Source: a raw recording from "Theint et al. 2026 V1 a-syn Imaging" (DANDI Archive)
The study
Lewy body dementias involve alpha-synuclein aggregates in cortical neurons and impaired visual perception. The authors inject primary visual cortex (V1) of Thy1-jRGECO1a mice with alpha-synuclein pre-formed fibrils, which seed aggregates, or a control solution, and image awake mice through a cranial window over the following months.

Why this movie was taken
It is one of many recordings made to compare spontaneous and visually evoked activity. Male mouse 123, head-fixed before a black screen, 7 months after injection, V1, 89 µm deep; the file does not say which injection it received. Left: jRGECO1a fluorescence, brighter when neurons and their processes fire; it does not report aggregates. Right: same field, dF/F against each pixel's 30th percentile in this clip, 0% black to +73% white; faint flickering grain is photon noise. No stimulus is given. The clip runs 0 to 59.6 s, 150 frames of 0.4 s, each averaging 4 raw frames (10 Hz), so faster events are blurred. Pixels 1.1 µm. Frames were rigidly aligned and smoothed; motion in depth and bleaching are uncorrected. It is an excerpt (raw frames 1126-1725 of 3000), not chosen for its content.

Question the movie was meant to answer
What spontaneous activity, if any, do the neurons and processes in this field show, and where and when?

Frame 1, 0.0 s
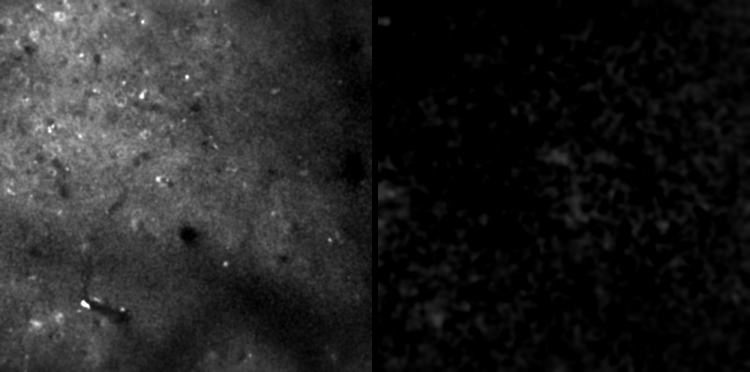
This is the superficial visual cortex of an awake mouse, about 89 µm down, probably layer 1 near its border with layer 2. Most of the tissue here should be neuropil: apical dendrites of pyramidal cells whose bodies lie deeper, interwoven with local and long-range axons. Thy1 drives jRGECO1a mainly in excitatory neurons. Spikes and dendritic depolarisation open calcium channels and the indicator brightens quickly. It also dims quickly: in Thy1-jRGECO1a visual cortex the half-decay after a response was 110-180 ms (PMC6181368), shorter than one frame here. Blood vessels lack the indicator, so they appear as dark, branching or round profiles, and the broad dim band is probably the shadow of a larger surface vessel. The small, very bright spots may be cut processes, small somata or indicator trapped in lysosomes, which these mice are known to accumulate (PMC6181368); brightness alone does not mean firing.

The recording asks what this network does without a visual stimulus, when internal drives such as arousal and movement can still recruit it.

At this moment the network is close to baseline. Only faint, diffuse calcium elevations rise above the noise, in a patch of mid-field neuropil, well away from the round vessel, and at the field's edge; they could be weak shared input or the tail of earlier activity. No individual cell or process stands out as firing strongly.

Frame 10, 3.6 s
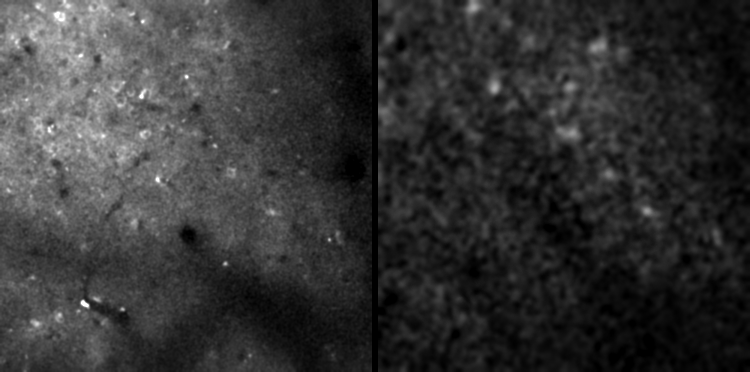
The network fires through scattered individual elements, dips together, and then shows a weak rise shared by the whole field. At 1.2 s one compact element beside a small vessel brightens sharply and has lost about half its signal by 1.6 s, as expected for a brief burst in a small cell body or a dendrite crossing the plane. Others follow at different places, one near the upper left corner at 2.0 s and one near the field's edge at 2.4 s. At 2.4 to 2.8 s the whole field falls about 10% below its usual level; by 3.6 s it stands about 8% above it, and several separate spots stand out, mostly away from the large vessel's shadow.

That combination suggests common input recruiting axons and dendrites along with a few more active cells. Arousal or movement could supply it, although neither is recorded, and in darkness running engaged only 28% of layer 2/3 excitatory neurons in other mice (PMC5030095). Some responding elements look ring-shaped, which fits small somata with indicator-free nuclei and so supports a plane near the top of layer 2. Small inert bright spots keep their brightness through the dip and the rise, so changes in laser power or in overlying blood are unlikely causes. Some motion in depth is not excluded.

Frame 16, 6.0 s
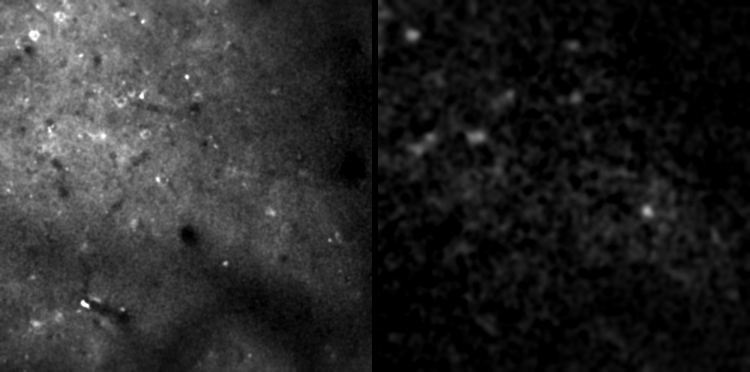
The shared neuropil rise drops by about a third at 4.4 s, lingers to 5.6 s and is nearly gone by 6.0 s, as activity becomes sparse and asynchronous, with individual elements taking turns. A small ring-shaped cell flashes at 4.0 s and is near baseline by 4.4 s, fitting one or a few spikes. Next, an elongated structure brightens from 4.4 s, peaks at 4.8 s as two linked spots and fades by 5.6 s, probably a dendrite segment or two adjoining elements. Another ring-shaped cell near the field's corner stays bright from 5.2 to 6.0 s, peaking at 5.6 s, which suggests a longer burst. A forked element, perhaps a soma with a process, peaks with it.

One compact element fires at 4.8 s and again at 6.0 s with a pause between, while another, beyond the round vessel, stays elevated throughout. The indicator clears within about a frame in these mice, so that is probably sustained firing.

Because neighbours stay quiet during these events, motion in depth is an unlikely cause. Local synaptic input and each cell's own excitability probably set the timing more than a common drive.

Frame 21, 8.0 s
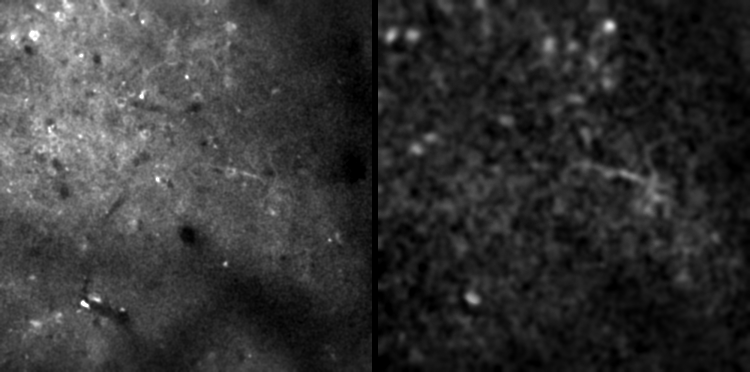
The network falls nearly silent, then re-engages abruptly. The long-lasting element beyond the round vessel dims at 6.4 s and is gone by 6.8 s, so its calcium does clear once drive stops. Two elements, near the upper edge and the upper left corner, brighten together at 6.8 s. At 7.2 s neuropil and most cells sit below baseline together, about 10% down, and only those two still show faintly. Inert bright spots do not dim, so this is probably a lull in shared input.

At 8.0 s the neuropil rises within one frame, the same two elements brighten again with several others, and a thin process lights up along roughly 80 µm, ending in a branched patch. This is probably a dendrite branch depolarised by synaptic input or back-propagating spikes; an axon is possible. Its whole visible length appears within 0.4 s, so no direction of spread can be read. Part of it was faintly visible at 6.4 s, so it was in the plane before and activity explains its brightening better than motion into focus.

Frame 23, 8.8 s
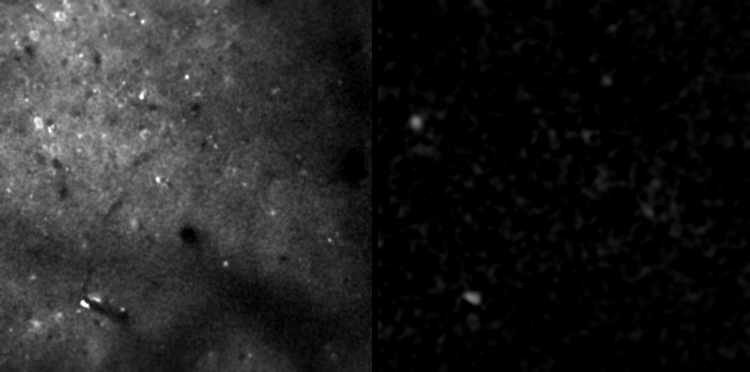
The shared activation at 8.0 s collapses, leaving a few elements on their own time course. By 8.4 s the neuropil and most of the small elements have dimmed. The long process has faded along its whole visible length, while its branched patch lingers weakly, as expected for a brief depolarisation followed by calcium clearance.

Two elements instead peak at or outlast 8.4 s. One, against the small vessel with very bright spots, reaches about 1.8 times its resting brightness and fills out into a partial ring roughly 14 µm across, so it is probably a small soma firing a burst, with a bright inclusion of its own. The other, nearer the upper edge, has a faint thin process leading to it, so it may be a small soma or a dendritic branch point. Both are dimmer but detectable at 8.8 s, when a different compact cell near the left edge brightens as its neighbours fade, so firing has not stopped altogether.

By 8.8 s almost the whole field is back at baseline or slightly below, a shallower fall than at 7.2 s. Inert bright spots hold steady through the rise and the fall, which favours a real loss of shared input over an instrument effect, although small motion in depth may add to it.

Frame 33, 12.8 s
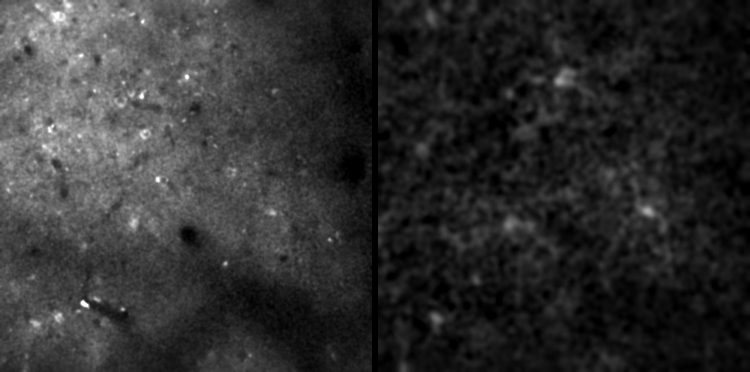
Firing passes between single cells, stops, then gives way to another weak rise across the field. The compact cell near the left edge that began brightening at 8.8 s is far brighter at 9.2 to 9.6 s and drops sharply by 10.0 s, as expected for a burst followed by calcium clearance; a slight new rise at 10.8 s probably reflects a few more spikes. A ring-shaped cell near the upper edge is weakly active at 10.0 s and strongly bright at 10.8 s, beside dimmer active elements. Because most of the field stays dim during both bursts, they are probably these neurons' own spiking.

At 11.2 s the whole field drops well below baseline and by 11.6 s nearly everything is silent. Different elements brighten at 12.0 s, and by 12.8 s the neuropil has risen broadly, with a branched element and spots on either side of the round vessel. This resembles 3.6 and 8.0 s and may be recurring common input. The thin oblique vessel keeps its usual contrast, so nothing points to a shift in depth as the cause of this rise.

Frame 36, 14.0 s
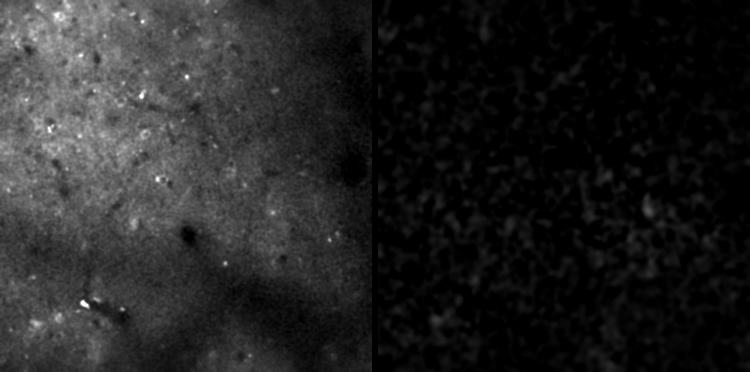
The shared rise at 12.8 s subsides while a few elements outlast it, and by 14.0 s the network is nearly silent again. The neuropil is already weaker at 13.2 s and close to baseline at 13.6 s, and the element beside the round vessel fades with it. The branched element near the upper edge now looks partly ring-shaped, with faint thin extensions, so it is probably a small soma with proximal dendrites. It stays bright through 13.2 s, dims by 13.6 s and is lost by 14.0 s.

A compact element beyond the round vessel instead peaks at 13.2 s, as the neuropil falls, and remains weakly visible at 14.0 s. That timing suggests its own later spikes or local dendritic input.

The neuropil declines over two to three frames rather than at once, and the vessels do not sharpen measurably as it goes. The fall is therefore probably shared input fading, with any shift in depth playing a minor part.

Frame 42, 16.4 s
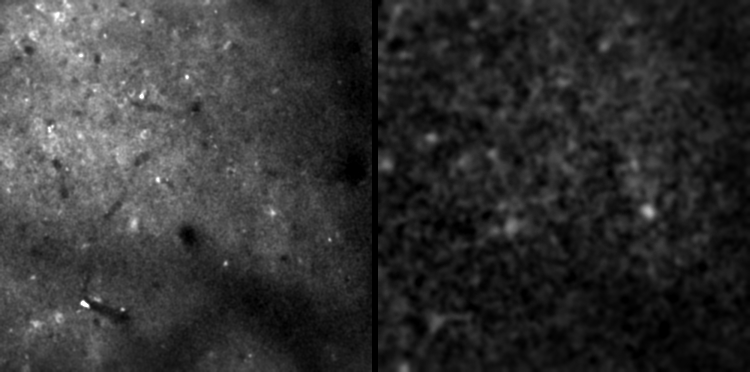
The network re-engages through a few strongly active elements, falls quiet, then lifts broadly again. The compact elements at the upper edge and near its left corner begin brightening together at 14.4 s, before the modest neuropil rise at 14.8 s, the same two that joined at 6.8 and 8.0 s. The upper-edge element is strongest at 14.8 to 15.2 s and near background by 16.0 s, fitting a burst of spikes followed by calcium clearance; the corner element is still faint then.

A triangular element with a short process, probably a small pyramidal-like soma or a dendritic branch point, is faint at 14.4 s, peaks at 14.8 s and is lost by 15.2 s. It sits on the line of the process that lit up at 8.0 s, so that process may belong to it. Of two close neighbours, one is already bright at 14.8 s and the other joins at 15.2 s, so shared input, if present, does not fully set their timing.

After near silence at 15.6 to 16.0 s, neuropil rises within one frame at 16.4 s, and the element beyond the round vessel reactivates. The oblique vessel is distinct both in the 15.6 s lull and in this rise, which weakens motion in depth as the sole cause without excluding it.

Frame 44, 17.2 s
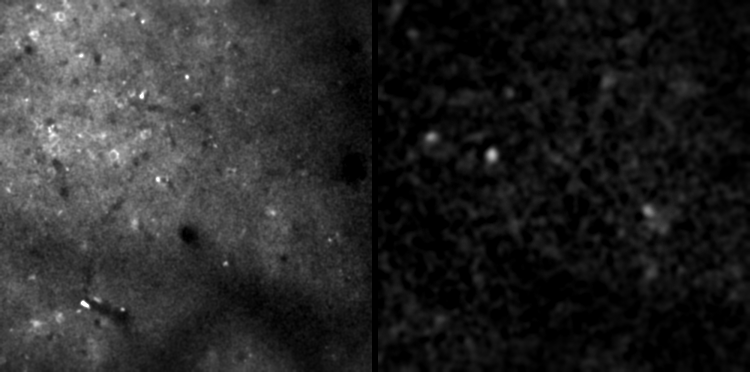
The broad activation at 16.4 s gives way to firing in a few cells. The neuropil is already lower at 16.8 s and close to baseline at 17.2 s. The element beside the round vessel fades with it, and a branched process near the lower left edge, faint at 16.4 s, loses its outline by 16.8 s, so both probably followed the shared input.

A small ring-shaped cell in the upper left part of the field does the opposite. It is only moderately raised at 16.4 s, jumps at 16.8 s and stays bright at 17.2 s, which suggests a spike burst growing as the shared drive wanes. Its dark centre fits an indicator-free nucleus. A neighbour by the bright cluster stays moderately active from 16.4 to 17.2 s, while the element beyond the round vessel dims over several frames, slower than the indicator clears, so it is probably still firing.

Neither the vessels nor the fixed bright structures change detectably between 16.8 and 17.2 s, so the handover from neuropil to single cells is probably neural.

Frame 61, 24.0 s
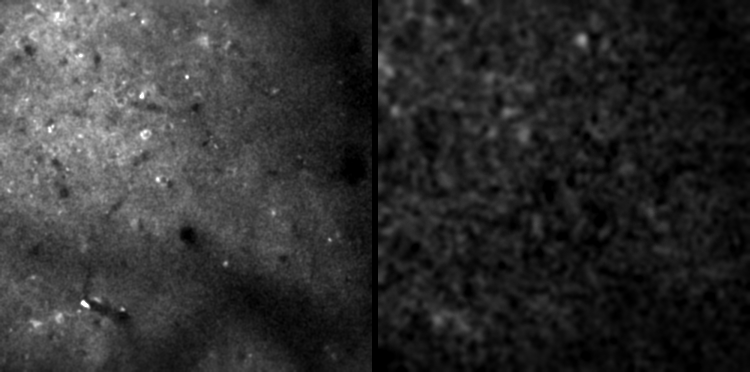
The network passes from single-cell firing through weak shared rises to its deepest quiet so far, then re-engages broadly. The ring-shaped cell active at 17.2 s is back at baseline by 18.4 s, while its neighbour by the bright cluster peaks at 17.6 s. Another cell, beside the paired bright spots and a small vessel in mid-field, fires briefly at 17.6 s and strongly at 19.2 to 19.6 s, with a short process on one side, so it is probably a small soma and proximal dendrite. It is near baseline by 20.8 s.

The field rises weakly at 20.4 and 21.2 s, most strongly in neuropil and spots beyond the vessel shadow, at the lower left. At 21.6 s only that patch stays raised, about 9%, while the rest falls to baseline or below. This suggests input reaching one patch of dendrites and axons, although fixed bright structures look most altered at 21.6 s, so uneven tissue motion could mimic it.

At 22.8 to 23.2 s almost everything is below baseline, about 11-13% under its usual level. Small vessels stay distinct and inert bright spots do not dim, so shared input has probably been lost. At 24.0 s neuropil rises again by about 11% across the whole field, with a compact upper-edge element brightest.

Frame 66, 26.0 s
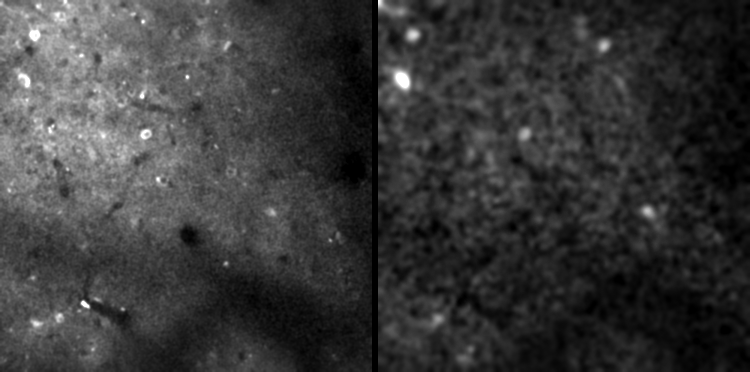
The broad rise that began at 24.0 s grows into the strongest shared activation so far, and several cells fire within it, each at its own moments. Neuropil stands 14-19% above baseline almost everywhere at 24.4 s, stays well above baseline through 25.6 s and peaks again at 26.0 s. Because the indicator clears within about a frame, this must be sustained or repeated input rather than one event decaying.

A C-shaped cell near the left edge, probably a small soma with an indicator-free nucleus, switches on at 24.4 s as a thin process lights up faintly nearby. At 24.8 s another compact cell below it joins, is weaker at 25.2 s and gone by 25.6 s. Upper-edge activity moves from one element at 24.4 s to another about 20 µm away at 24.8 to 25.2 s, so two neighbours take turns.

The C-shaped cell drops sharply at 25.2 s, returns at 25.6 s and is near its brightest again at 26.0 s. This suggests two bursts, but fixed structures also look unusual at 25.2 s, so a brief depth shift may explain the gap.

At 26.0 s a corner cell, the mid-field ring-shaped soma, an upper element and the one beyond the round vessel brighten together on the renewed neuropil peak, which suggests strong common input recruiting a sparse subset.

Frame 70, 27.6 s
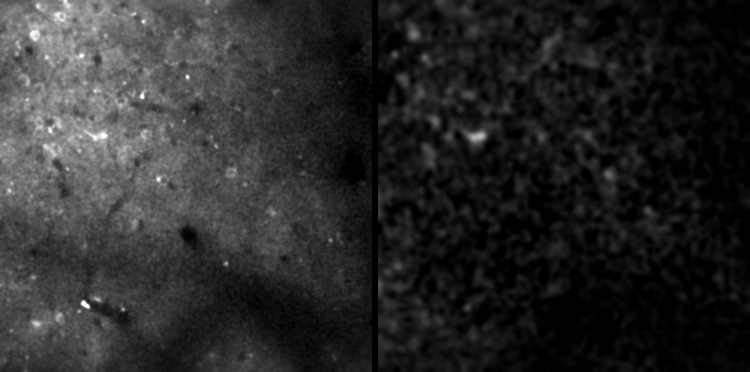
Firing passes from the corner and C-shaped cells to a branched element, as the long shared activation gives its last peak and ends. The mid-field soma is back near baseline by 26.4 s, so it probably fired only briefly. The C-shaped cell stays bright through 26.8 s, falls below half by 27.2 s and is nearly gone at 27.6 s. The corner cell is brightest at 26.4 s, stays bright to 27.2 s and fades by 27.6 s with a dark centre now visible, which supports a soma with an indicator-free nucleus. These different durations suggest separate bursts.

The neuropil, lower but still raised at 26.4 to 26.8 s, peaks again at 27.2 s as the branched element, left of mid-field, lights up with a thin process. It is probably a dendritic branch point or small soma with a proximal dendrite, and its visible parts brighten within one frame. It lies where the compact element fired at 4.8 and 6.0 s. By 27.6 s the neuropil has fallen by about two thirds but the branched element persists, suggesting stronger local depolarisation or spiking. Single-frame field-wide falls of this size recur while inert spots stay steady, so loss of shared input is the likelier reading.

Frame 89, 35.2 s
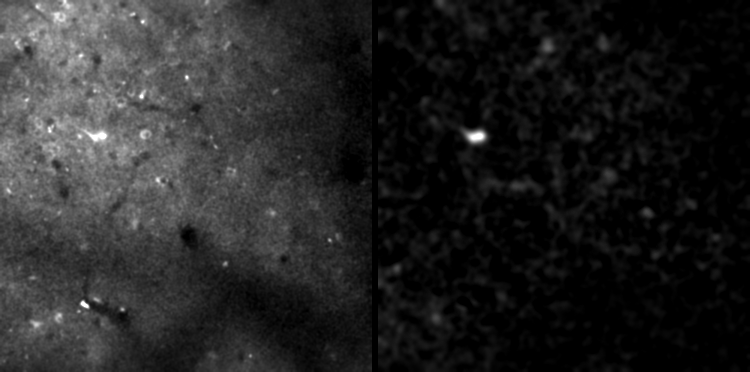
The network fires its strongest bursts so far in a few cells, falls nearly silent, then reactivates the branched element. By 28.8 s that element is quiet and the mid-field ring-shaped soma is bright over a modest neuropil rise. At 30.0 s two corner cells are active; one, with a short process, is stronger from 30.4 to 31.2 s while the other fades.

A compact cell beside the round vessel is intensely bright at 31.2 to 31.6 s, with neuropil low. It weakens at 32.0 s, is intense again at 32.4 s and is largely over by 33.2 s, so it fires at least two bursts. The ring-shaped soma is active again at 32.8 s, during another broad rise, and at 33.6 s.

At 34.0 s almost everything is below baseline. At 34.4 s, with neuropil barely above baseline, the branched element and its process switch on within one frame, brighter than at 27.6 s, together with the ring-shaped soma. A broad neuropil rise follows at 34.8 s and is over by 35.2 s, but the branched element stays intense throughout, about 0.8 s at least. Its early start and late end favour its own spiking or local dendritic depolarisation, perhaps triggered by the input that also recruited its neighbour.

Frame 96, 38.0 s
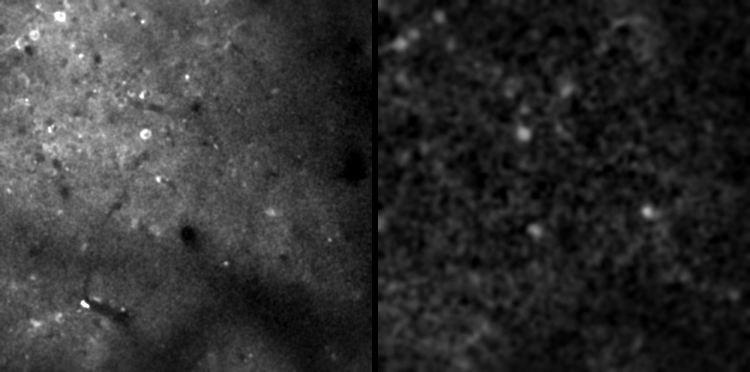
The network drops into another near-complete lull, then re-engages cell by cell before a shared rise. At 35.6 s neuropil is below baseline almost everywhere and the branched element has dimmed to about a third; it is near background by 36.0 s, which fits the fast calcium clearance expected after a burst ends.

The mid-field ring-shaped soma fires at 36.4 s, when neuropil is only weakly raised, keeps part of its signal at 36.8 s as the field returns to baseline, weakens at 37.2 s and is bright again at 38.0 s. It can therefore fire both in quiet periods and alongside the shared signal.

At 37.6 s neuropil lifts broadly as a corner cell, elements beside and beyond the round vessel, and patches at the lower left brighten. By 38.0 s the lower-left patches have merged into the general rise, the corner cell is dimmer, and its neighbours and a thin curved process near the upper edge stand out. This staggered recruitment suggests common input that each cell answers on its own timing. The oblique vessel stays visible, making depth motion less likely as the sole cause.

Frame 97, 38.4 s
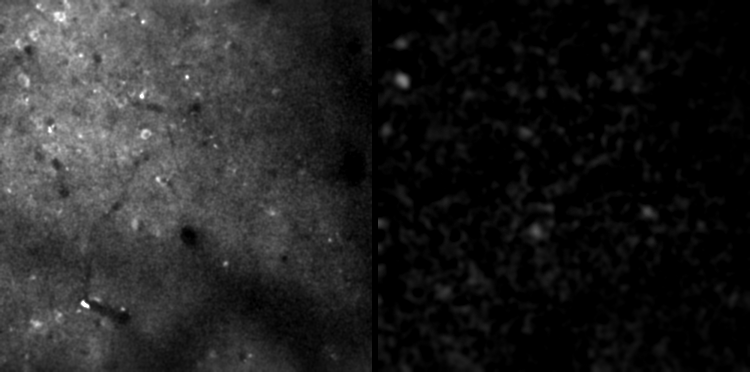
The shared rise at 38.0 s collapses within one frame, while one cell near the left edge brightens against the trend. This is the C-shaped soma that burst at 24.4 to 26.8 s: it was only weakly raised at 38.0 s and is now the brightest element, though less than half as bright as in those bursts, with its immediate surroundings quiet. That again suggests spiking driven by its own inputs or excitability rather than by the shared signal.

The mid-field ring-shaped soma and the element beyond the round vessel lose most of their signal, and the curved process near the upper edge is no longer visible. The element beside the round vessel is dimmer but still detectable, as expected if calcium is still clearing after a brief burst.

Loss of common input is the simplest explanation for the field-wide drop: the oblique vessel keeps its usual contrast, so nothing here shows that the plane has moved.

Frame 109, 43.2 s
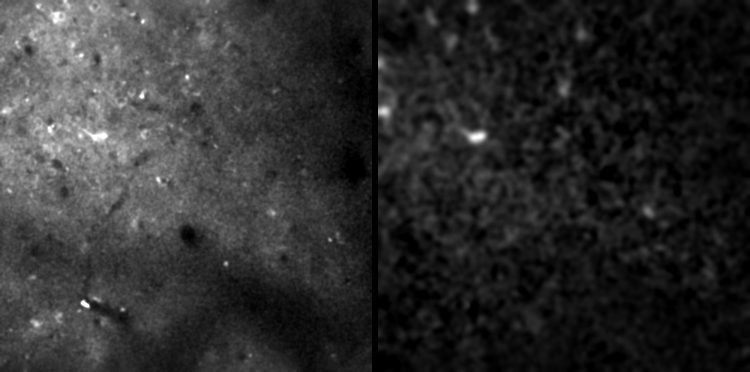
Firing passes from the C-shaped cell to a corner cell, then to a thin process, before the branched element reactivates with another shared rise. By 39.2 s the C-shaped cell is quiet. The corner cell above it, still quiet at 38.4 s, is active at 38.8 s and intensely bright at 39.2 s along with a process running to the field's edge, while neuropil stays low. It is much dimmer at 40.0 s, fitting a spike burst from a soma with a proximal dendrite.

At 40.0 s the neuropil lifts, elements beside the round vessel brighten, and a straight process appears left of mid-field. The process is still faintly visible at 41.6 s, after the neuropil has fallen. That is far longer than the indicator needs to clear, so repeated local depolarisation probably outlasts the shared input.

After near silence at 42.4 s, the branched element and its process are very bright at 43.2 s, with a left-edge cell and raised neuropil, strongest on the left. Common input is plausible. The oblique vessel is at least as distinct as usual, which gives no support to a depth shift.

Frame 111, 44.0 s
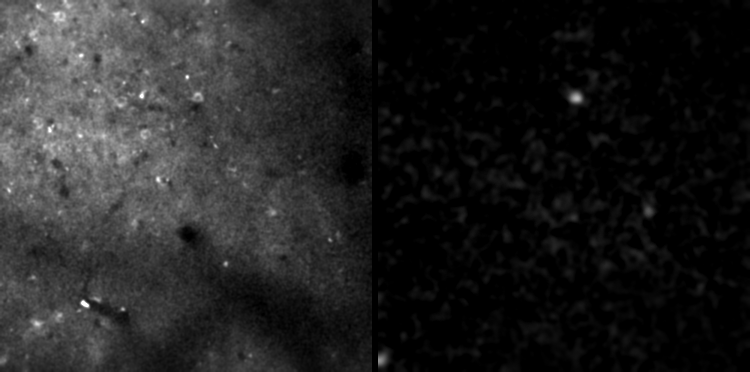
The shared activation at 43.2 s subsides in two steps, and firing passes to other cells as it goes. By 43.6 s the neuropil is lower, the left-edge cell is near background and the branched element keeps only part of its signal, without its process. It is lost by 44.0 s, as expected for calcium clearance after a brief burst.

The element beyond the round vessel peaks later, at 43.6 s, and is still faintly raised at 44.0 s, so it again answers on its own timing.

A ring-shaped cell beside a small vessel, the element that opened the clip's activity at 1.2 s rather than the mid-field soma, is only faintly raised at 43.6 s and bright at 44.0 s, when most neuropil is at or below baseline. A cell cut by the lower left corner brightens with it. Both brighten while their surroundings are silent, and the rest of the field does not change in step, so spiking is the likelier explanation for each.

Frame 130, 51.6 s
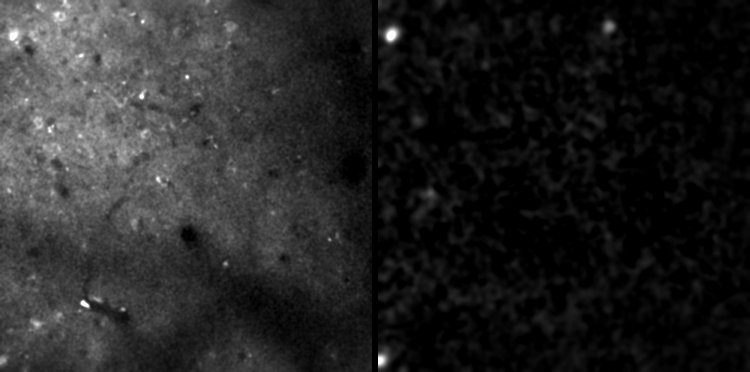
The network keeps a modest level of activity for several seconds, falls into another deep lull, then re-engages some of the same cells. The small-vessel cell active at 44.0 s is quiet by 45.2 s and only weakly raised at 46.4 s. A cell near the upper left corner is intensely bright from 44.4 to 45.2 s, keeps firing at a lower level through 47.2 s and is faint by 48.0 s. Three seconds far exceeds the indicator's decay, so this is probably repeated spiking. The lower-left corner cell is bright at 44.4 to 44.8 s, dims, then fires again at 46.4 and 47.2 s. A weak broad rise at 47.2 s brings in a strong compact cell near the upper edge.

At 49.2 to 50.4 s neuropil and nearly all cells lie near or below baseline. The oblique vessel stays visible, so lost shared input is plausible.

At 51.2 s the upper-left and lower-left cells are intensely bright again with an upper-edge ring-shaped soma, over only weak neuropil; by 51.6 s the upper-edge soma is already fading while the others persist. The three were also active together at 46.4 s, the upper-edge one weakly. They lie roughly 240 to 400 µm apart, so they may share a sparse input rather than local contacts. The upper-left and upper-edge pair had already fired together at 6.8, 8.0 and 14.8 s.

